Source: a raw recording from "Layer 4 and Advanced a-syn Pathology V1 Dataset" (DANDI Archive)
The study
Alpha-synuclein preformed fibrils, which seed Lewy-like aggregates, were injected into mouse primary visual cortex (V1), and neuronal calcium was imaged there in vivo. The collection covers layer 4 (Scnn1a-Cre:GCaMP8s mice, 3-6 months after injection) and advanced pathology (Thy1-jRGECO1a mice, 11-13 months).

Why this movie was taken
It is one of many recordings, a spontaneous activity run in live Thy1-jRGECO1a mouse 1223, 12 months after injection. The file does not say whether this mouse got fibrils or was a control. Two-photon imaging of jRGECO1a, a red calcium indicator in excitatory neurons that brightens when they fire; it does not label aggregates. Left: fluorescence, fixed contrast. Right: dF/F in the same field, against each pixel's 30th percentile in the clip, 0% (black) to +34% (white); fine speckle is noise and embossed edges are tissue motion. The clip is an excerpt (raw frames 489-1088 of 3000, acquired at 10 Hz), 4 raw frames averaged per frame: 150 frames, 0 to 59.6 s, about 0.4 s apart. Frames were rigidly aligned and smoothed in time and space, so brief events are blurred. Scale not recorded; the picture may be rotated or mirrored. It was not chosen for its content and may be uneventful.

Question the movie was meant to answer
Which cells, if any, change in calcium signal during spontaneous activity, when, and are any changes isolated or shared across the field?

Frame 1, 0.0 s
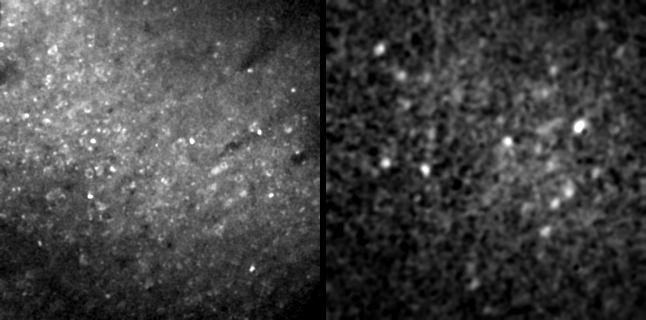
The system is a patch of mouse primary visual cortex, where excitatory pyramidal neurons sit among a dense neuropil of dendrites and axons, crossed by blood vessels that probably cast the dark oblique streaks. When a neuron fires, voltage-gated channels admit calcium, jRGECO1a binds it and brightens, and the signal outlasts the spikes while pumps and exchangers clear the calcium. Without a stimulus set by the experimenter, firing reflects recurrent circuit drive and brain state. The recording asks whether that activity stays in single cells or is shared, in a cohort where seeded alpha-synuclein may disturb excitability; this mouse's treatment is unknown.

At the start, roughly ten scattered, soma-sized sites stand above baseline, the strongest in the vessel-side half, with a looser group of weaker ones nearby. The neuropil is itself modestly raised, by about 6% over much of the field, so some shared activity may already be under way. Some neurons appear as rings because the indicator carries a nuclear export signal in this mouse line (PMC6181368). Several of the brightest compact spots show no dF/F rise; they are possibly lysosomal indicator, which accumulates in Thy1-jRGECO1a neurons (PMC6181368), or lipofuscin, so brightness alone does not mean firing. One frame cannot show whether the elevated cells are rising or decaying.

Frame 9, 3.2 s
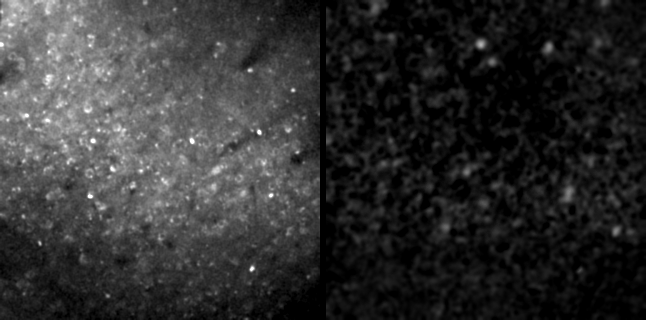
Firing passes between small, changing sets of neurons, and one brief shared rise comes and goes. Most of the strongest cells at the start were on their way down: the two on the side away from the vessels fade by 0.4 s, and the brightest vessel-side cell and a central one by 1.2 s. Different cells then rise; one central neuron peaks near 1.6 s and is back near baseline by 2.8 s. Events of about a second fit brief spike bursts; the indicator's own half-decay in this line is only about 0.11 to 0.18 s (PMC6181368), so burst length and the clip's time averaging probably set most of that duration.

Neuropil calcium ebbs until 1.2 s, lifts across the field from 2.0 s, crests near 2.4 s above its starting level, and has collapsed by 3.2 s. This probably reflects a pulse of shared synaptic and dendritic activity.

Two separated neurons join weakly at 2.0 s, are strong from 2.4 to 2.8 s and dim at 3.2 s, as a nearby third brightens. Two others burst in the same rise, one peaking at 2.0 s and one at 2.4 s. Common input could link them, each with its own timing. One member of the early weak group remains faintly raised.

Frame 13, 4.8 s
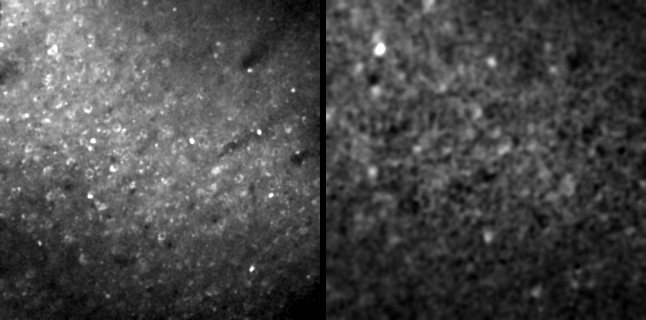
The circuit moves from a lull into a shared rise in activity. The two separated neurons active at 2.8 s finish decaying by about 4.0 s, while the neuropil stays near baseline. One neuron on the dimmer flank and another far away in the densely labelled region, opposite the vessels, then rise. More somata join at 4.4 s as the neuropil starts to lift, and by 4.8 s it is raised across most of the field, most clearly in the densely labelled half, where it averages about 11% against 5% in the vessel-side lower part.

Neuropil signal pools calcium from many dendrites and axons, so this probably reflects common drive, such as a brain-state fluctuation, though a slight focal shift could add to it. In mouse V1, stimulus-independent neuropil fluctuations are coherent over at least 200 micrometres and depend on brain state (PMC5519560).

Individual neurons keep their own timing. The dense-region cell jumps to the display maximum at 4.8 s, probably a stronger burst, whereas the flank cell is already fading. One of the two separated neurons fires again at 4.8 s, so cells can be re-recruited within about two seconds; the third neuron noted at 3.2 s does not return.

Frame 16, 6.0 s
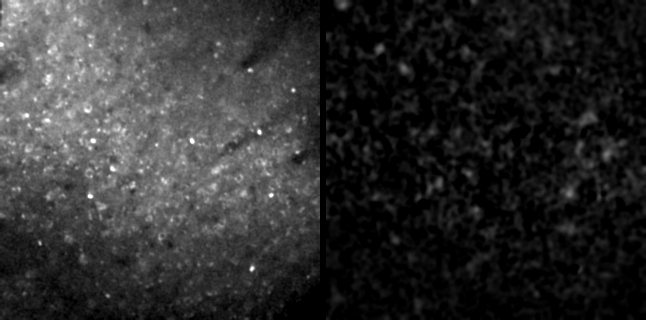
The shared rise crests and then collapses. Neuropil calcium is highest near 5.2 s, when more neurons join, including a close pair and two others in the densely labelled half and one on the dimmer flank. By 5.6 s the neuropil has begun to subside although several of these cells remain active, as expected if shared synaptic drive wanes while individual bursts outlast it. One vessel-side neuron brightens at 5.6 s and is still weakly raised at 6.0 s.

The strong dense-region cell stays at the display maximum through 5.6 s, probably through sustained firing, yet is only faint at 6.0 s. The neuropil falls almost everywhere in that same step. A fall this fast is compatible with firing simply stopping, because jRGECO1a signals in this mouse line halve in about 0.11 to 0.18 s (PMC6181368). The persistently bright structures keep their contrast to within about 1%, so a focal shift is not needed to explain the drop, although the tissue does move slightly sideways. A faint new spot near the strong cell is too weak to call firing.

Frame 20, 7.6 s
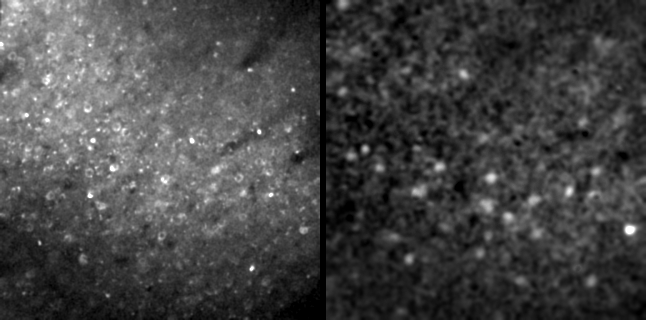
The circuit reaches a second lull and then builds another shared rise. Neuropil calcium is lowest at 6.4 s, when only a few somata, mainly vessel-side, stand out. It lifts first away from the densely labelled region at 6.8 s, then across most of the field by 7.2 s, and is higher still at 7.6 s. The previous rise was clearest in the densely labelled half, so the two events probably recruit different territories, although uneven focal change could mimic this: some cell outlines sharpen and dark pits mark displaced bright structures.

Neurons join in sequence. One vessel-side cell peaks at 6.8 s and fades by 7.2 s; a lower central neuron peaks at 7.2 s and is waning at 7.6 s. A cell near the field edge, inconspicuous at 6.8 s, reaches the display maximum at 7.6 s, probably through a strong burst, as more than a dozen others are raised. This staggering fits shared drive that raises firing probability, with each neuron's inputs setting its timing.

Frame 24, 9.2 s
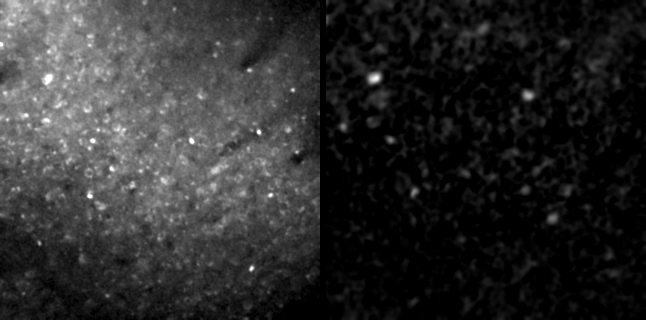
The second shared rise breaks up into staggered single-cell events before activity subsides. While neuropil calcium is still high at 8.0 s, the edge cell is already decaying, and it is inconspicuous by 8.4 s. A central neuron that was moderately raised at 7.6 s reaches the display maximum at 8.0 and 8.4 s, probably through a stronger or longer burst, then fades at 8.8 s and is lost by 9.2 s.

As most early participants dim, two distant neurons take over. One lies in the densely labelled region and the other toward the vessels; both are weak at 8.4 s and strong at 8.8 s. The dense-region cell stays strong at 9.2 s while the other wanes, so neurons can fire out of phase with the population.

Neuropil declines at 8.8 s and falls almost everywhere at 9.2 s, when many soma rings also lose definition and the persistently bright structures lose about 7% of their contrast. Shared drive may be waning, but here a focal shift probably exaggerates the drop. A spot that rises at 8.4 s lies against a persistently bright compact structure that stays in place while a small body beside it brightens, so firing of an adjoining neuron is plausible.

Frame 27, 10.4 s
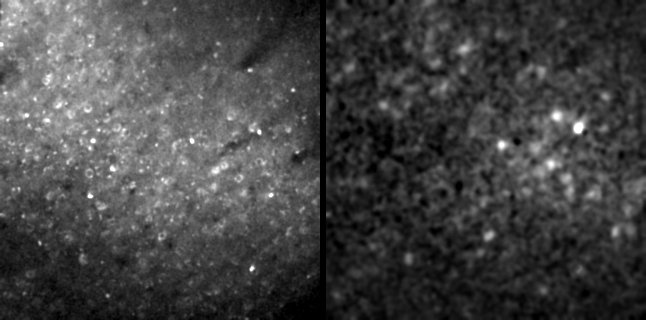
The circuit passes through its third lull and starts another shared rise, this time strongest among the vessel-side neurons. At 9.6 s the neuropil falls further and the two late-active cells are only faint. One neuron just below the vessel streak is already weakly raised then; it is strong at 10.0 s and slightly dimmer at 10.4 s. Other cells join in order: a more central neuron is weak at 10.0 s and strong at 10.4 s, while one nearer the vessel stands out only at 10.4 s.

Neuropil calcium lifts mainly in this half at 10.0 s, then across most of the field, which probably reflects common drive with a local bias, as individual cells burst on their own schedules. However, soma outlines sharpen at 10.0 s as the signal returns, so refocusing probably inflates the rise. The brightest spot is a neuron lying against a persistently bright structure at the vessel streak: its ring-shaped soma brightens in raw fluorescence while the structure stays in place, which supports real firing.

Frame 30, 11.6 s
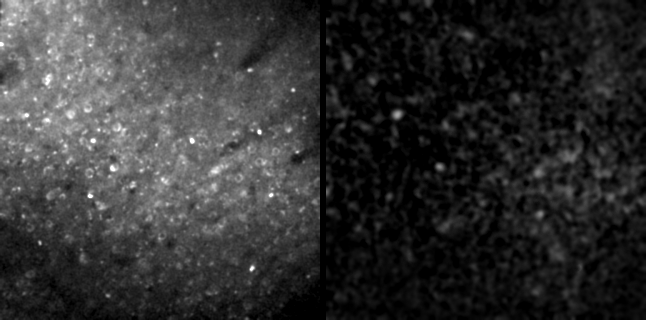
The third shared rise spreads and then collapses as firing passes from the early vessel-side neurons to others. Neuropil calcium lifts further across most of the field at 10.8 s, while the more central neuron fades, and the one nearer the vessel is lost by 11.2 s. The cell below the vessel streak also dims as a close neighbour brightens, so adjacent neurons burst in turn.

Two neurons in the densely labelled region, not obvious at 10.4 s, rise together at 10.8 s, are stronger at 11.2 s and remain weakly raised at 11.6 s. They outlast the neuropil crest, which is already subsiding at 11.2 s; this may reflect common late input, or chance overlap.

Neuropil falls almost everywhere at 11.6 s, least on the vessel side. The persistently bright structures barely change contrast, and the indicator is fast enough to follow such a fall, so waning drive explains most of it. The brightest neuron, against the bright structure at the vessel streak, peaks at 10.4 to 10.8 s, dims at 11.2 s and is nearly back to baseline at 11.6 s, with its soma ring fading in raw fluorescence as expected after a burst.

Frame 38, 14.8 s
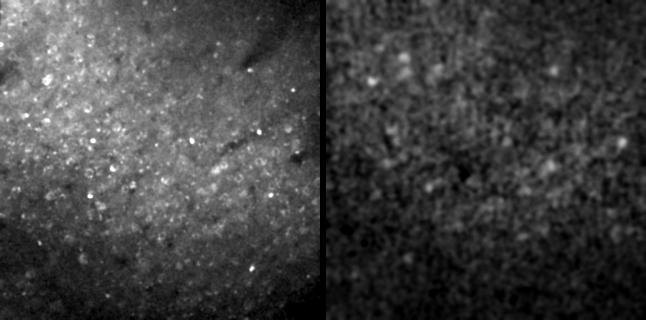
The circuit falls into a fourth lull, with neuropil calcium lowest from 12.0 to 13.2 s, then builds another shared rise favouring the densely labelled half. Isolated firing persists through the lull: several vessel-side neurons stand out at 12.0 s and are lost by 12.8 s, a dense-region neuron bursts most strongly at 12.4 s, and another farther into that region is raised from 12.8 to 13.6 s.

Two central neurons are strong at 13.6 s, before the neuropil lifts broadly at 14.4 s. Both were raised at 11.6 to 12.0 s and then quietened, so the same cells are re-recruited, perhaps because they are especially excitable or share strong input. One stays strong at 14.4 s but is lost by 14.8 s, when others, including one beyond the vessel streak, stand out. A close pair in the dense region is brightest at 14.4 s and already fading.

The brightest dense-region spot at 14.8 s is the soma that burst at 8.8 to 9.2 s. It holds bright puncta of its own, and its body fills in as it brightens, so renewed firing is likely. Neuropil remains high while soma and bright-structure contrast hold nearly steady, which favours shared drive over refocusing.

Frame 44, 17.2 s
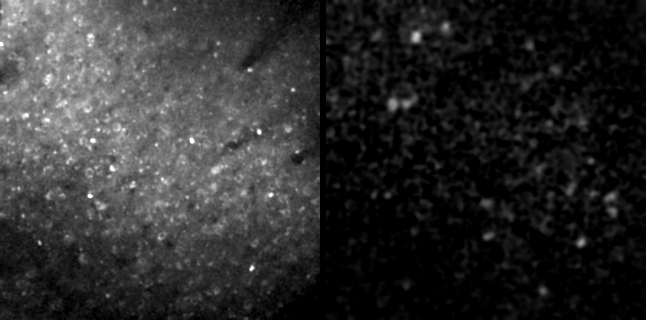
The fourth shared rise dips and then surges again, with recruitment passing from the vessel side to much of the field. Several vessel-side neurons are raised together at 15.2 s and some persist at 15.6 s while the neuropil subsides, consistent with common local input.

A neuron just beyond the vessel streak, weak at 15.6 s, is at the display maximum from 16.0 to 16.4 s. Its soma also brightens in raw fluorescence, by more than 60%, which fits a strong burst. Neuropil lifts again by 16.4 s, when three dense-region neurons are strong. One gains an active close neighbour at 16.8 s, as the vessel-streak cell wanes.

At 17.2 s the neuropil collapses almost everywhere. The persistently bright structures keep their contrast, so waning drive is the likelier cause, with at most a slight sideways movement. The close pair remains faintly raised, and two other dense-region cells stand out.

The dense-region soma with bright puncta peaks at 15.2 s and fades by 16.0 s without an obvious dark pit, as expected for a brief burst.

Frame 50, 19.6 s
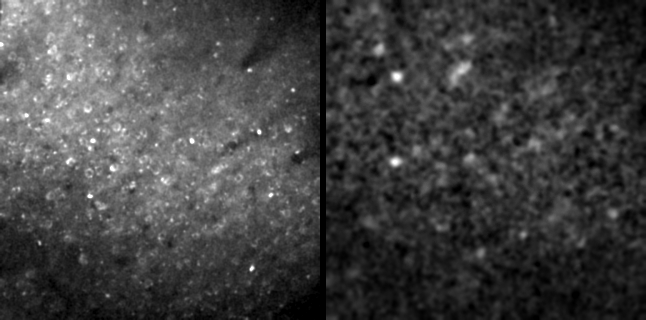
The circuit drops into its deepest lull so far, then starts a fifth shared rise. As the rest of the field quietens, the two dense-region neurons left at 17.2 s both reach the display maximum at 17.6 s, so they burst with little population support; the neuropil lifts only slightly, mainly in their half, at 18.0 s. One wanes at 18.0 s and is lost by 18.4 s. The other stays strong through 18.0 s and then fades, which suggests a longer burst. The close pair is lost by 17.6 s.

At 18.8 s almost no soma or neuropil stands above baseline. Recurrent drive has probably lapsed: the persistently bright structures are as sharp as before, so the drop is not explained by focus.

Neuropil lifts at 19.2 s and more broadly at 19.6 s. Two dense-half neurons, weak at 19.2 s, become strong together, and their somata also brighten in raw fluorescence, favouring real firing. An elongated patch brightens nearby, possibly adjoining neurons or local dendrites. A dark pit at 19.6 s suggests some displacement, but overall sharpness does not change as the neuropil rises.

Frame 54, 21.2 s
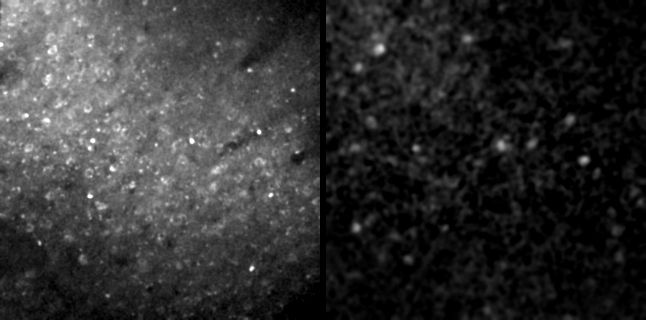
The fifth shared rise crests and fades, as firing passes through a relay of neurons. Neuropil calcium is highest at 20.0 s, wanes gradually through 20.8 s, then falls sharply at 21.2 s, most on the vessel side. Of the two dense-half neurons that rose together, one has largely decayed by 20.0 s while the other stays strong until 20.4 s, so shared onset did not mean equal burst length.

A vessel-side neuron far from them is strong at 20.0 and 20.4 s, approaching the display maximum, and is faint by 20.8 s. Another, beside the upper vessel streak, fires from 20.4 to 20.8 s. A dense-region neuron strengthens at 20.8 s and stays raised at 21.2 s alongside a weaker neighbour, outlasting the population.

Several somata stand out only at 21.2 s. One near the vessel also gains a clearer ring in raw fluorescence, so either firing or a focal shift could explain it. The spots flanking a persistently bright central structure are similarly uncertain.

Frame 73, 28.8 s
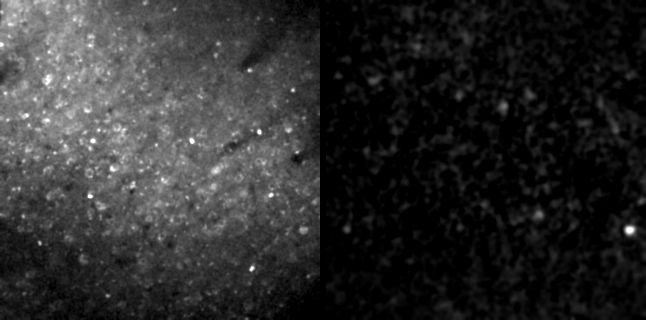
The circuit goes through three more shared rises, near 23.6, 26.4 and 28.0 s, separated by deep lulls, and ends with one neuron outlasting the last of them. At 22.4 s neuropil calcium is near baseline, yet a few separated neurons are active. One, between the vessel streaks, reaches the display maximum at 22.8 s, before the population lifts, peaks near a doubling of its raw fluorescence at 23.2 s and is already waning at 23.6 s, when a dense-half neuron peaks. The first burst therefore started independently of the rise. Dark pits mark slight displacement, but the bright structures do not sharpen. Neither cell stands out at 24.8 s, when others do.

The 26.4 s rise recruits largely different neurons, including three on the vessel side, so similar population drive does not reactivate a fixed ensemble.

At 27.2 s nearly every soma and the neuropil are quiet. Neuropil then lifts again at 28.0 to 28.4 s, least toward the dim flank, and a vessel-side edge neuron climbs to the display maximum with it, its soma about 60% brighter in raw fluorescence. At 28.8 s the neuropil has collapsed while this cell remains at maximum, so its burst probably began under shared drive and was prolonged by its own inputs or excitability.

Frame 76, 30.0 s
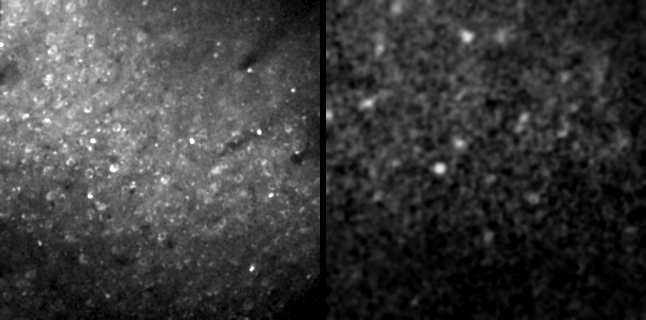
The circuit leaves its lull and starts another shared rise, while the edge neuron's prolonged burst dies away. That cell stays strong at 29.2 s, when the rest of the field is almost silent, dims at 29.6 s and is lost by 30.0 s. This decline over about a second is slower than the indicator's half-decay of 0.11 to 0.18 s in this line (PMC6181368), so its firing probably tapers off rather than stopping abruptly. Having joined the previous rise, it outlasts it and falls as neuropil calcium climbs again, so its burst length is set separately from the population.

Neuropil lifts broadly at 29.6 s, then further at 30.0 s, mostly in the densely labelled half. A neuron there, barely raised at 29.2 s, is strong at both times, and its soma also brightens in raw fluorescence, supporting a real burst; a close neighbour rises with it. Two others farther into that half strengthen only at 30.0 s, as a neuron on the dimmer flank is already fading. Common drive with staggered bursts probably explains this, since the persistently bright structures hardly change contrast as the neuropil rises.

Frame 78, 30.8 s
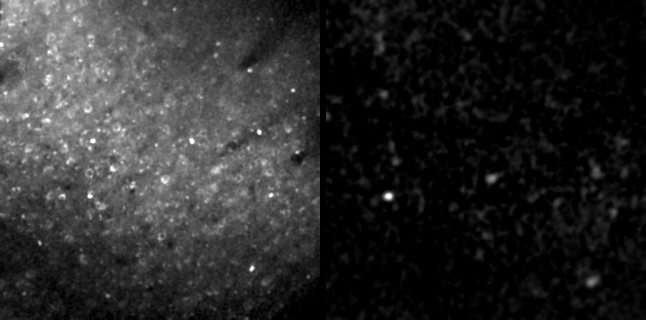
The shared rise collapses within about 0.8 s, and firing passes to a few neurons that mostly act alone. Neuropil calcium falls at 30.4 s, lingering in the densely labelled half, and reaches near baseline by 30.8 s. The strong dense-half neuron dims at 30.4 s and is lost by 30.8 s, while its close neighbour has almost gone by 30.4 s. Another dense-half neuron, already modestly raised at 30.0 s, holds its signal at 30.4 s as the population subsides, then fades.

One neuron near the border with the dimmer flank, barely raised at 30.0 s, becomes strong at 30.4 s and hits the display maximum at 30.8 s. Its soma also becomes conspicuous in raw fluorescence, so a real burst is likely. Rising against a falling neuropil, it probably follows its own inputs, or responds late to the shared drive. A distant flank neuron strengthens more weakly alongside it. A central spot also stands out weakly; it is the neuron that burst at 8.0 to 8.4 s, whose soma carries a bright punctum, so renewed weak firing is plausible.

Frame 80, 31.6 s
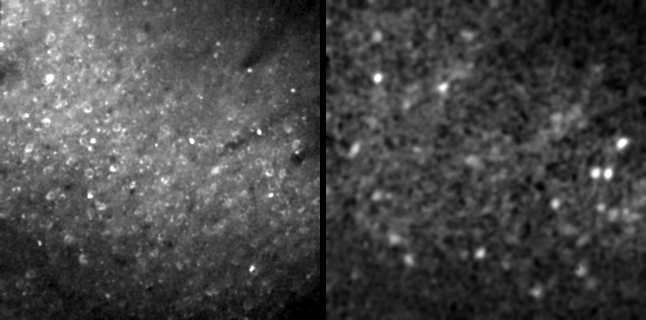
The circuit begins another shared rise within a second of the last collapse, as the neurons that had been firing against the lull go quiet. The border neuron dims from the display maximum at 31.2 s and no longer stands out at 31.6 s, while neuropil calcium climbs, so its burst was out of phase with the population. The distant flank neuron fades too, and so does the central one.

Vessel-side neurons lead: at 31.2 s one is already strong, with a weaker close neighbour and a third nearby. By 31.6 s all three are at or near the display maximum, and their somata also stand out more in raw fluorescence, supporting real bursts, probably from common local input. A dense-half neuron, weak at 31.2 s, then peaks and its soma brightens clearly; another joins only at 31.6 s.

Neuropil is now raised across most of the field, consistent with spreading shared drive, though slight refocusing may add a little.

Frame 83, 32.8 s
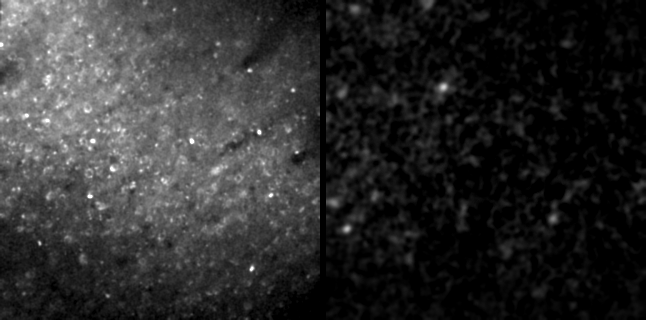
The shared rise crests at 31.6 to 32.0 s and collapses by 32.8 s, while one dense-half neuron bursts strongly enough to outlast it. That cell, the late joiner at 31.6 s, stays at the display maximum from 32.0 to 32.4 s and is still raised at 32.8 s. A thin process running obliquely from its soma brightens at 31.6 s and is clearest at 32.0 s, with a fainter extension on the opposite side; by 32.4 s it is shorter and dimmer although the soma has hardly changed, and it has gone by 32.8 s. It is probably a proximal dendrite, whose small volume would clear calcium faster than the soma, although it could belong to a neighbour.

The early leaders drop out in turn: one vessel-side cell has largely faded by 32.0 s, its close neighbour by 32.4 s and the third by 32.8 s. The first dense-half neuron also decays by 32.4 s.

Neuropil calcium lingers in the dense half, then falls almost everywhere at 32.8 s, by about a tenth from its crest. The persistently bright structures lose only about 4% of their contrast, so a focal shift can account for part of this at most. A neuron low on the flank side brightens against that fall, consistent with independent firing.

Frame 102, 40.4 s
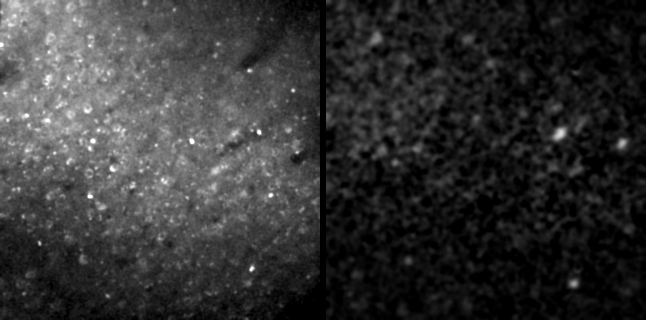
The circuit alternates between shared rises and deep lulls, with some of its strongest bursts falling between the rises. A dense-half neuron with a bright punctum in its soma bursts at 34.4 to 34.8 s as weak neuropil activity ebbs; its whole soma brightens, so this is probably real firing. At 36.0 s the field is almost silent, the deepest lull so far. The same neuron fires again at 36.4 to 36.8 s, as a vessel-side edge cell also rises and the neuropil climbs to a crest near 37.2 s.

As that rise fades, three neighbouring neurons in the densely labelled half reach or approach the display maximum at 38.0 s, and their somata brighten in raw fluorescence, so common local input probably drives them. One was already strong at 34.0 s and then quiet, so it is re-recruited. All three are lost by 39.2 s.

The edge cell then bursts a second time, reaching the display maximum from 38.4 to 38.8 s with its soma over 50% brighter while the neuropil is near its lowest, which a field-wide change would not produce. Its own inputs or excitability probably sustain it. A neuron beside the vessel streak fires from 39.2 s and remains strong at 40.4 s, through another shared rise that crests near 40.0 s and lingers in the dense half.

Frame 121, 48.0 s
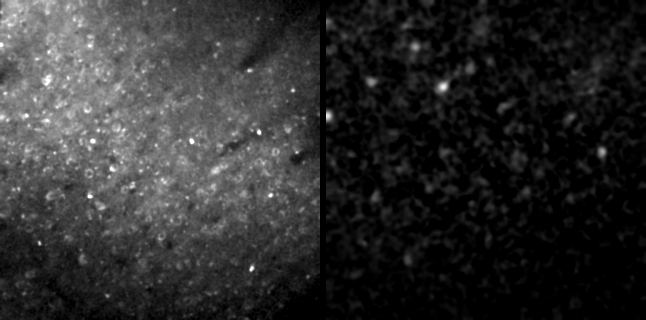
The circuit alternates between lulls and population rises, while its strongest single-cell bursts stay loosely tied to either. The vessel-side and flank neurons active at 40.4 s are lost in the near-silent lull at 41.6 s, when one neuron near the dim flank stands out. It is still raised at 43.2 s and faint at 44.0 s, so it fires repeatedly or for longer. A central neuron, the one that burst at 8.0 s, is at the display maximum at 42.4 and 42.8 s and its soma becomes conspicuous in raw fluorescence, with only a weak neuropil lift around it; both signs are gone by 43.6 s, as expected for a real, brief burst.

Neuropil calcium then lifts across the field, cresting near 45.2 to 45.6 s with only a few weak somata. Distributed synaptic activity or axons from cells outside the plane could cause this; the persistently bright structures do not sharpen, so refocusing is unlikely. A second rise crests at 47.2 to 47.6 s, strongest in the densely labelled half, where one neuron reaches the display maximum. A vessel-side cell peaks with it, its soma ring visible in raw fluorescence. At 48.0 s the neuropil has ebbed and these two are fading, while two other dense-half neurons reach their peaks, again suggesting individually timed firing.

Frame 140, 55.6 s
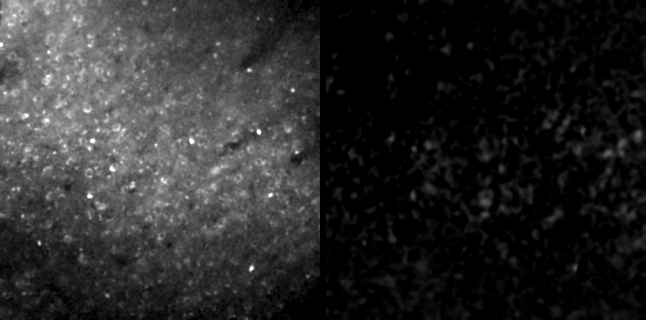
The circuit falls into another deep lull, produces one very strong burst, then passes through a weak shared rise and quietens again. The neurons active at 48.0 s have faded by 49.2 s, when a few vessel-side sites are weakly raised. A dense-half neuron fires from 49.6 s, at the crest of a slight neuropil lift, and is at the display maximum at 50.0 and 50.4 s, when that lift has faded; its soma is about 60% brighter in raw fluorescence. A faint extension from it is possibly a proximal dendrite. The burst is gone by 51.2 s, so it outlasts the population, probably through that cell's own inputs or excitability.

From about 51 to 53 s the persistently bright structures lose up to a tenth of their contrast, so tissue movement or a focal shift is larger here. Even so, individual somata brighten distinctly: a dense-half neuron bursts at 52.4 to 52.8 s, before the neuropil lifts weakly at 53.2 s as two separated neurons on the vessel side of the field burst. One is lost by 54.4 s, while the other remains raised. Firing then favours a close dense-half pair, one of which is at maximum from 53.6 s and the other only at 54.4 s, suggesting local input with staggered timing. By 55.6 s nearly every soma is quiet, with only weak neuropil signal lingering centrally and on the vessel side.

